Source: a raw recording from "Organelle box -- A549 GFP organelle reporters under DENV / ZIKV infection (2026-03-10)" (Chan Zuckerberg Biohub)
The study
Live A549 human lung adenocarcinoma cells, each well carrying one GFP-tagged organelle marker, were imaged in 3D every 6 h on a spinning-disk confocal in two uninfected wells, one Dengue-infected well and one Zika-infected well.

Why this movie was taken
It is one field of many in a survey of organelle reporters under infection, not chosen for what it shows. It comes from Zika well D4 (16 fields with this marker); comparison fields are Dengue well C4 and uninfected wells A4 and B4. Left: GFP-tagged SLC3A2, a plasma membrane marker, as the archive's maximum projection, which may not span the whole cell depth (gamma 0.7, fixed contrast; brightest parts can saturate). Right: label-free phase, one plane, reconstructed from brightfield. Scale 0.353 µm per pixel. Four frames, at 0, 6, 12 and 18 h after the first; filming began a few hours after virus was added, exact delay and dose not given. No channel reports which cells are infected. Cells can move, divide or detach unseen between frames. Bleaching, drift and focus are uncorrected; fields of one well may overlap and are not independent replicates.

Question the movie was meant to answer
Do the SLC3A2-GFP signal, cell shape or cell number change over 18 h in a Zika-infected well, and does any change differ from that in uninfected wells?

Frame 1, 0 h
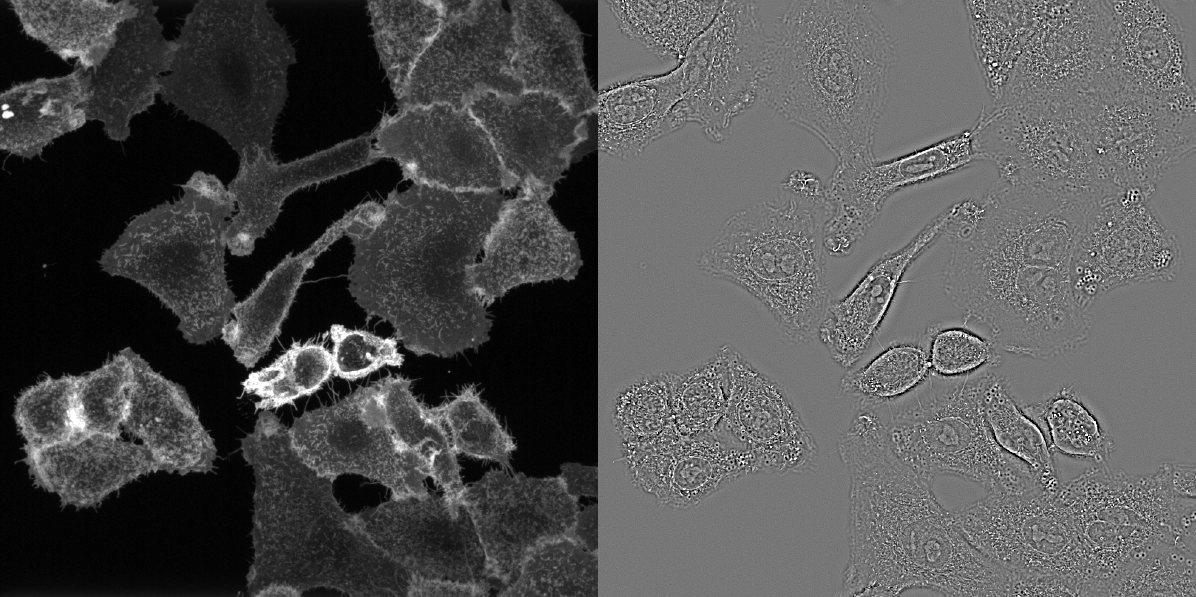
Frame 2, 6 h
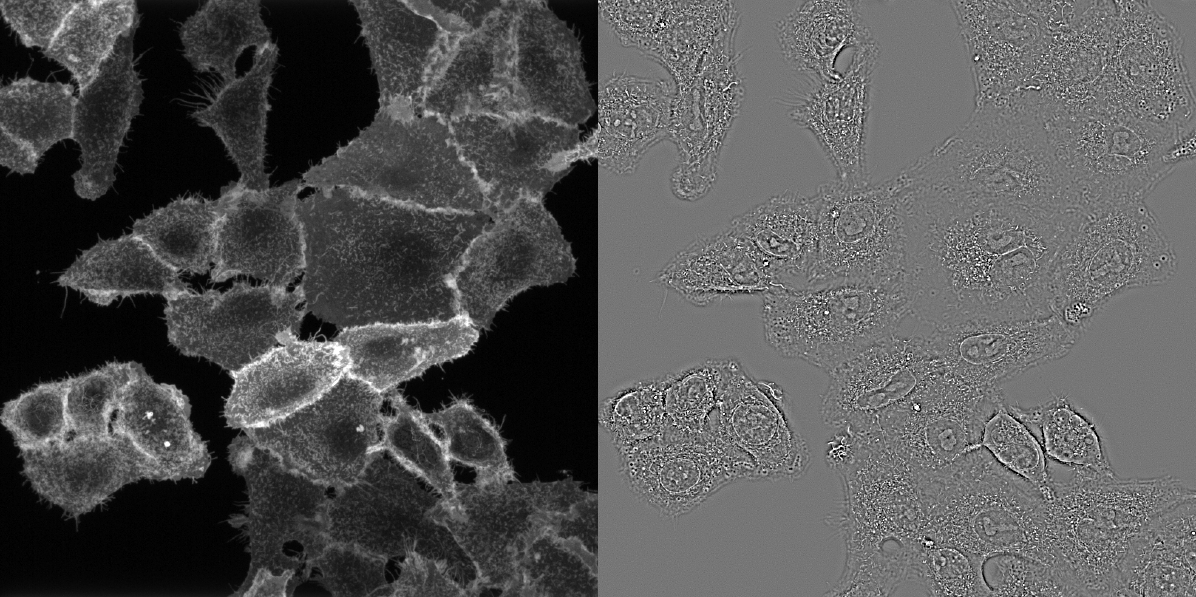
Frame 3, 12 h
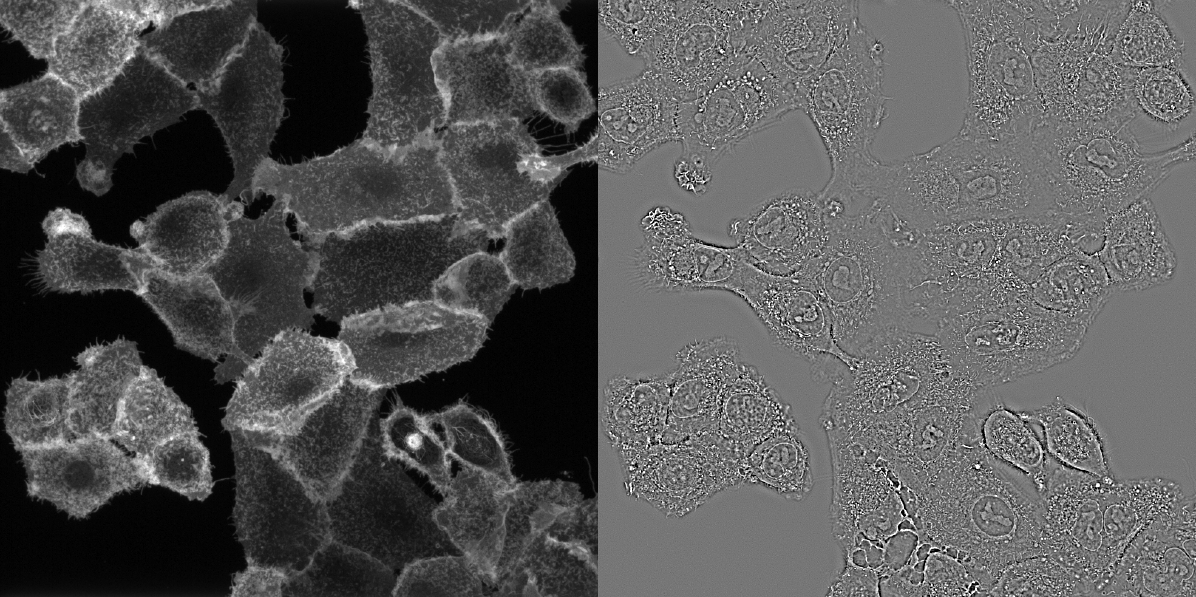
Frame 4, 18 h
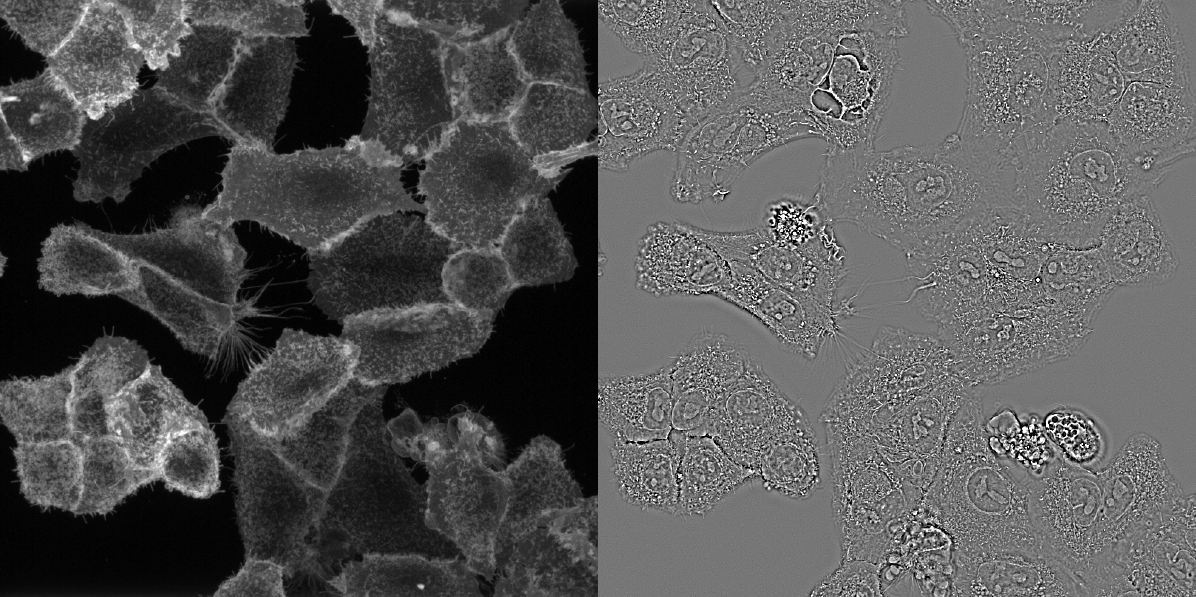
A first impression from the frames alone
Granule-free pockets under continuous SLC3A2, followed by local collapse. Seen: at 12 h branching, sharply outlined pockets run along borders and beside nuclei. At 18 h a disorderly vesicle cluster occupies this place. The SLC3A2 signal over the pockets is not drawn into matching bright outlines. Inference: ordinary plasma membrane lining the pockets might be expected to add edge signal, so weak outlines would slightly favour an internal, SLC3A2-poor compartment such as swollen ER. The limited projection depth and fluid trapped beneath cells remain real alternatives. Known from other work: Zika can cause ER-derived vacuoles in human cells. The order, pockets before collapse, is the valuable part, but it rests on two frames.

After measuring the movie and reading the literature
Clear pockets inside cells in virus-treated wells
Large clear pockets appeared in some lung cells in all four movies examined from Zika or Dengue wells and in neither of two uninfected movies; they resemble vacuoles already described for Zika, but what they are and whether the virus caused them was not tested.

The key tests cannot be run here: nothing marks infected cells, the ER, endosomes or outside fluid, and no z-stack is available. What follows is therefore about appearance and occurrence, not cause.

Zika-infected cells are known to form large vacuoles and die. The first reader saw granule-free pockets at 12 h at the lower edge of this field and a heap of vesicles there at 18 h, and suggested an internal compartment poor in SLC3A2.

The pockets are there. They are absent at that site at 0 and 6 h and form branching chambers at 12 h. Debris and a break in the SLC3A2 sheet follow at 18 h. A second cell, intact at 12 h, has pockets round its granular centre at 18 h.

They recur in 4 of 4 infected-well movies (three Zika, one Dengue) and 0 of 2 uninfected movies. In 48 shuffled tiles, 10 of 32 infected and 0 of 16 uninfected were positive. This is weak evidence. By movie the exact one-sided probability is 1 in 15; there are two wells on each side; tiles share cells; I had seen the movies; one of five doubtful tiles was uninfected; and an automatic detector did not find the difference.

SLC3A2 signal lies over all 20 distinct measured regions, over 20 times background. Yet 7 of 20 have a significantly brighter rim and 7 of 20 are significantly dim, where about one is expected. So the claim of a continuous signal without outlines holds only in part. My control, gaps in the membrane sheet, was selected for darkness and is partly circular.

Could the data processing produce this? The phase pockets do not come from the GFP projection, but phase is one plane, high-contrast and reconstructed, so pockets at other heights could be missed in uninfected cells. The apparent continuity of SLC3A2 could come from the projection: membrane above or below a pocket would hide an absent or internal wall. Excerpting matters too: I saw 6 of 47 fields.

The best explanation is intracellular vacuolization, with ER origin taken from the literature. Macropinosomes, trapped fluid (serious at the 12 h site, which follows a three-cell junction) and cytoplasmic shrinkage remain open.

Pockets before collapse is one event. Of three debris sites noted at 18 h in this movie, only one had pockets at 12 h, and six unseen hours prevent a test.

The record reports no result and has no paper. The nearest opened source is a review, PMC6971992, which already describes Zika vacuoles leading to paraptosis-like death; the original report could not be opened. What is left as new is the paired phase and SLC3A2 view in A549, including one Dengue field: a new case of a known kind.

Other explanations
1. Macropinosome or endosome swelling: about 20%. For: raised SLC3A2 rims at 7 of 20 regions and bright SLC3A2 patches beside pocketed DENV_14 cells. Against: 13 of 20 have no significant rim. Needs an outside dye and endosome marker; cannot be run.
2. Fluid trapped under or between cells: about 15% overall, about 30% for the main frame-3 site, where pockets follow a three-cell junction and SLC3A2 gaps lay nearby at 6 h. Against: some examples surround the granular centre within one footprint. Needs a z-stack or outside dye; cannot be run.
3. Cytoplasm shrinking from a membrane still attached: about 15%; fits the same pictures, not excluded.
4. Cell borders, gaps, focus or single-plane effects: about 5%. Dark slits occur in uninfected fields but not as enclosed multi-chamber pockets.
Separately from what the pockets are, a well or density effect or chance could explain the infected-uninfected difference (about 30%).

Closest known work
Nearest opened: PMC6971992, a review stating that time-lapse and electron microscopy showed extensive ER-derived vacuoles in ZIKV-infected cells ending in paraptosis-like death, citing Monel 2017. Same: vacuoles, then death. Differs: no SLC3A2 and not this dataset. PMC5470047 (Monel 2017): attempted, not in the open collection, so its cell types and any A549 or Dengue data were not checked. PMC9555206 (opened): says vacuolization was reported in HeLa, fibroblasts and astrocytes; 217 of 247 ZIKV-infected neural progenitors were vacuole-positive. PMC7508361 (opened): ZIKV-infected myoblasts, strong vacuolization, caspase-independent. PMC11496782 (opened): label-free imaging after virus infection; passages seen do not report this. Abstracts only: PMC7697661 (vacuoles with apoptosis in neural progenitors), PMC13288479 (juxtanuclear replication-vesicle clusters in ZIKV-infected A549, not pockets), PMC9267113 (drug-induced methuosis in A549). My searches gave no hit on SLC3A2 in flavivirus infection. Left as new: only the paired phase and SLC3A2 view of such pockets in A549, with one Dengue field.

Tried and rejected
The automatic detector did not discriminate. Pockets as open gaps in the monolayer: unlikely, since all 20 regions carry SLC3A2 signal, though the hole control is partly circular. No SLC3A2 outline at all: rejected, 7 of 20 have one. Pockets as a general precursor of death: not supported; of the three debris sites noted in the main movie at 18 h, one had pockets at 12 h, with six hours unseen between. A third uninfected movie could not be opened. Not run: phase-selected gap control; blind scoring of frames 1-2 and of unseen fields.

